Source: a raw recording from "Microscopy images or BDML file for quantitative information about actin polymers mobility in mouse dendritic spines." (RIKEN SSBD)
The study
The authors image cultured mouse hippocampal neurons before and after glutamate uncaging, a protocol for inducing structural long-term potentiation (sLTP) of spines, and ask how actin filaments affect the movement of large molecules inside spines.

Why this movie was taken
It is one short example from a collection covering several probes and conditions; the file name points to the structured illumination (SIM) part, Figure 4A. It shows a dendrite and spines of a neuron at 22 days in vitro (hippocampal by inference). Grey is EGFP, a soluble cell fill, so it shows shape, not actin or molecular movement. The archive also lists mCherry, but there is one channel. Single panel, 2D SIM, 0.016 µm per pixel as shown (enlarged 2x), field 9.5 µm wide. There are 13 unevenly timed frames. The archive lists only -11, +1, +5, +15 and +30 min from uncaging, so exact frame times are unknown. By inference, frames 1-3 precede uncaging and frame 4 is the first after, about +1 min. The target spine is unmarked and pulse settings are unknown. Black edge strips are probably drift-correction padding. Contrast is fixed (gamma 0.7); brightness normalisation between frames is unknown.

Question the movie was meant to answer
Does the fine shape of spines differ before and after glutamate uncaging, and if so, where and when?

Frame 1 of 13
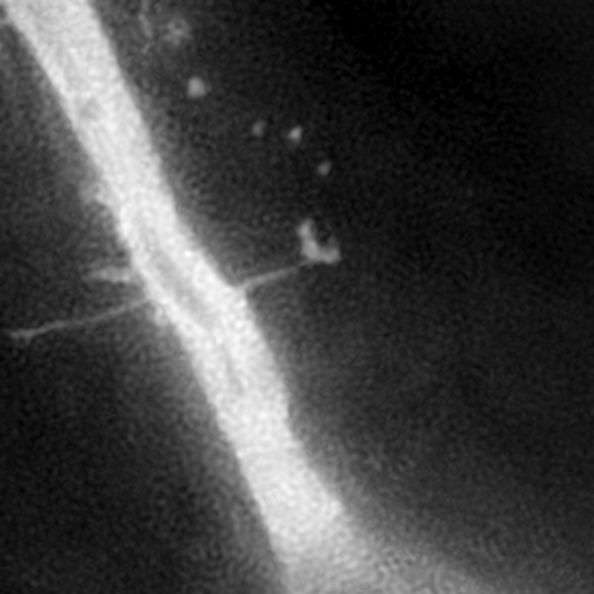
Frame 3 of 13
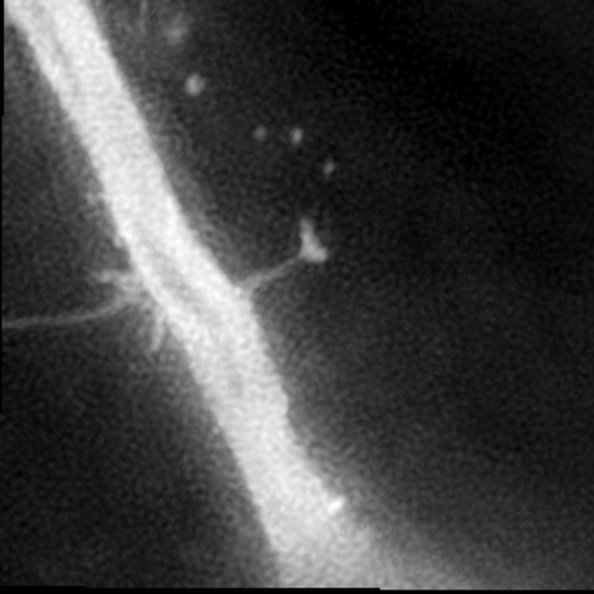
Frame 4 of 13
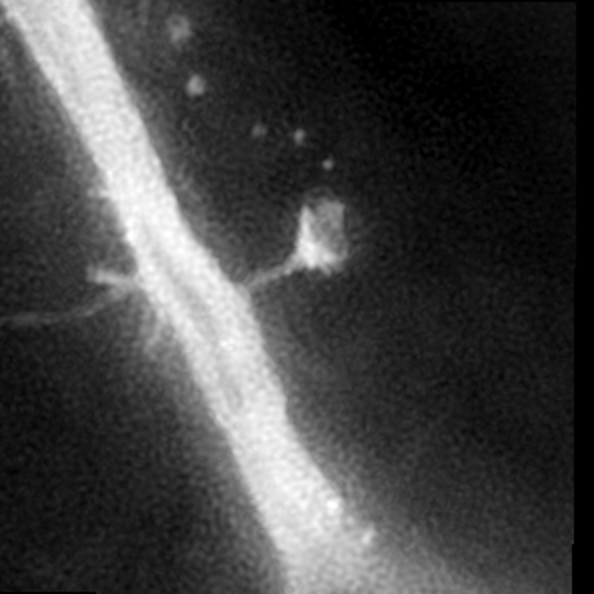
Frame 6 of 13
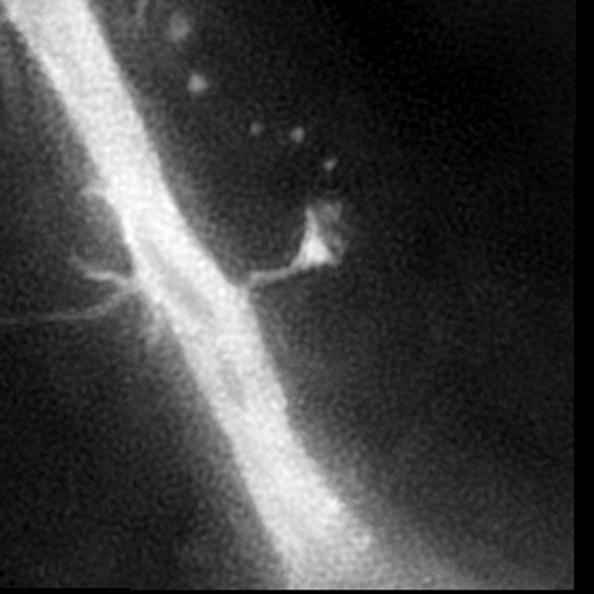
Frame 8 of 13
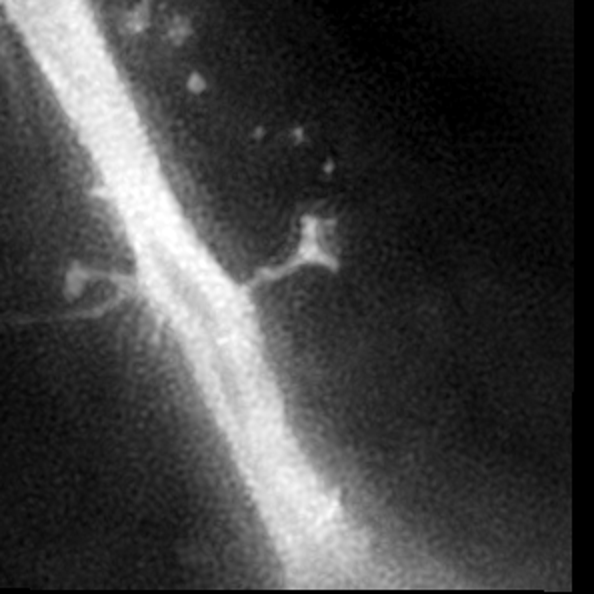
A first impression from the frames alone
Two persistent ribs seem to frame the transient sheet and outlast it. The head has an upright arm and a shorter lower foot in frame 1. In frames 4-5 the bright ridge and base lie in about the same places and the dim sheet fills the angle between them. When the sheet goes, an arm and a foot are seen again (frames 8, 11 and 13). The spine may therefore keep a stable architecture, set by stable actin, the postsynaptic density or an adhering bouton, and stretch a labile web across it. This is a more specific idea than a head that swells and shrinks: the shape is remembered while the size changes. That the ribs are the same structures throughout is inference.

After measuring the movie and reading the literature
One spine's head layout outlasts its brief swelling
In one nerve-cell spine, a broad thin flap grew for a while after apparent glutamate stimulation, and when it shrank two limbs again stood out in roughly their old layout, although the lower limb had moved and tilted and both limbs had also swelled and shrunk.

Three tests the idea needs could not be run: 3D imaging, markers for synapse and stable actin, and comparison with unstimulated heads. Everything below concerns one spine.

The spine has a thin neck and a two-limbed head, an upright arm and a lower foot. In frame 4, inferred to be the first after uncaging, a broad dim sheet fills the angle between them. It shrinks over frames 5-8, and by frame 9 limbs stand out again.

Several measurements go against two fixed ribs. The foot tip moves through 370 nm, more than half the sheet edge's travel, and had drawn back before stimulation. The foot also tilts from about 0 to about 30 degrees. The arm ends about 80 nm from where it began. The original footprint gained 2.4-2.7 times its light in frames 4-5 and lost it again, so limbs and sheet swelled together. A neck-side limb joins in late frames. Thresholded heads before and after overlap only by 0.21-0.53. A mirrored head matches as well as the true one in 2 of 10 later frames and nearly as well in the rest.

What survives is narrower. Arm and foot are distinct bands in 13 of 13 frames, including on top of the sheet. The arm lies within 96 nm of its starting place in 10 of 13 frames, and the foot band's height in 11 of 13. The arm's full range is 150 nm while the sheet edge in the same rows moves 590 nm. With the neck masked, the head matches its earlier self better unturned than turned by 45 degrees or more in 10 of 10 later frames. So a rough layout and orientation persist, firmly for the arm and loosely for the foot.

Bleaching, drift and saturation do not explain this. A single optical plane might: folds of one curved plate could look like an arm and a foot. The dye fills the cytoplasm, so thickness is inferred, and identity of the limbs, stable actin, postsynaptic density and bouton contact are untested.

The best reading is an already lobed head that throws out a transient thin expansion and withdraws it. The nearest paper opened, PMC6427002, found by 3D-SIM that concave synapse-facing surfaces persist after uncaging and called them a core structural element. Stable and labile actin pools are also established (PMC4122166). Left as new is one example of a limb layout outlasting a sheet. The source paper was not found, and 0 of 3 other movies resolve head limbs. This is a modest new case of a known kind.

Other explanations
1. Generic geometry: a head tied to one neck, shrinking to its old size, resembles itself, and L and Y shapes are alike. For: mirrored heads fit nearly as well, and as well in 2 of 10 frames. Against: large rotations lose in 10 of 10 with the neck masked; the arm lies away from the neck. Likelihood 0.3.
2. Projection: arm and foot are folds or rims of one curved plate seen in a single 2D SIM plane. For: a dim centre at the junction in frame 9 and flaps from both limbs. Against: near-background signal beside the limbs in frames 1-3 and 9-13. Cannot be excluded without z. Likelihood 0.25, may combine with others.
3. The foot regrows as a different limb in a similar place. For: tip range 370 nm, changed tilt, new neck-side limb. Against: a band in that place in 13 of 13 frames. Likelihood 0.35, foot only.
4. SIM reconstruction, drift or display artefact. Against: dendrite correlation at least 0.994, bands at least 10 SD, negligible saturation. Likelihood below 0.03 for the bands existing.

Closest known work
Nearest: PMC6427002 (opened; Nat Commun 2019), 3D-SIM of GFP-filled cultured hippocampal spines with uncaging. Same: part of the head's shape, a concave face tied to the synapse, persists while size changes, and is proposed as a core structural element. Differs: surface curvature in several spines (n=6 stimulated for the concavity measure), a lasting enlargement, and an adhesion test with neurexin-Fc. Left as new: only a described example of a limb layout outlasting a transient sheet, in one spine.
PMC4122166 (opened; review): stable, dynamic and enlargement actin pools, summarising Honkura 2008; no shape memory.
PMC12274606 (opened; Commun Biol 2025): stable actin prolongs spine geometry after LTP, by model and FRAP; growth maintenance, not return to a lobed shape.
PMC3197663 (opened): live spines at shared boutons; nothing on limbs in the passages searched.
PMC6123351 (opened): review, no match.
PMC2771285, PMC3022016 (not opened, abstracts): PALM of spine actin and shape change.

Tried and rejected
Puncta as landmarks: peaks jumped between dim spots, so the dendrite was used. Neck as a second reference for the foot: no steadier (8-19 px). Overlap of thresholded heads: pre against frames 9-12 only 0.36-0.53, frame 13 0.21-0.27; this counts against close overlap, though it depends on the threshold. Foot slope fits in frames 6 and 10: spoiled by sheet flaps. Left hooked protrusion as a moving control: correlation stayed 0.93-0.98, probably from dendrite glow, so the control failed; the sheet edge served instead. Averaged-head mirror test (0.88 against 0.83) was replaced by the per-frame version.

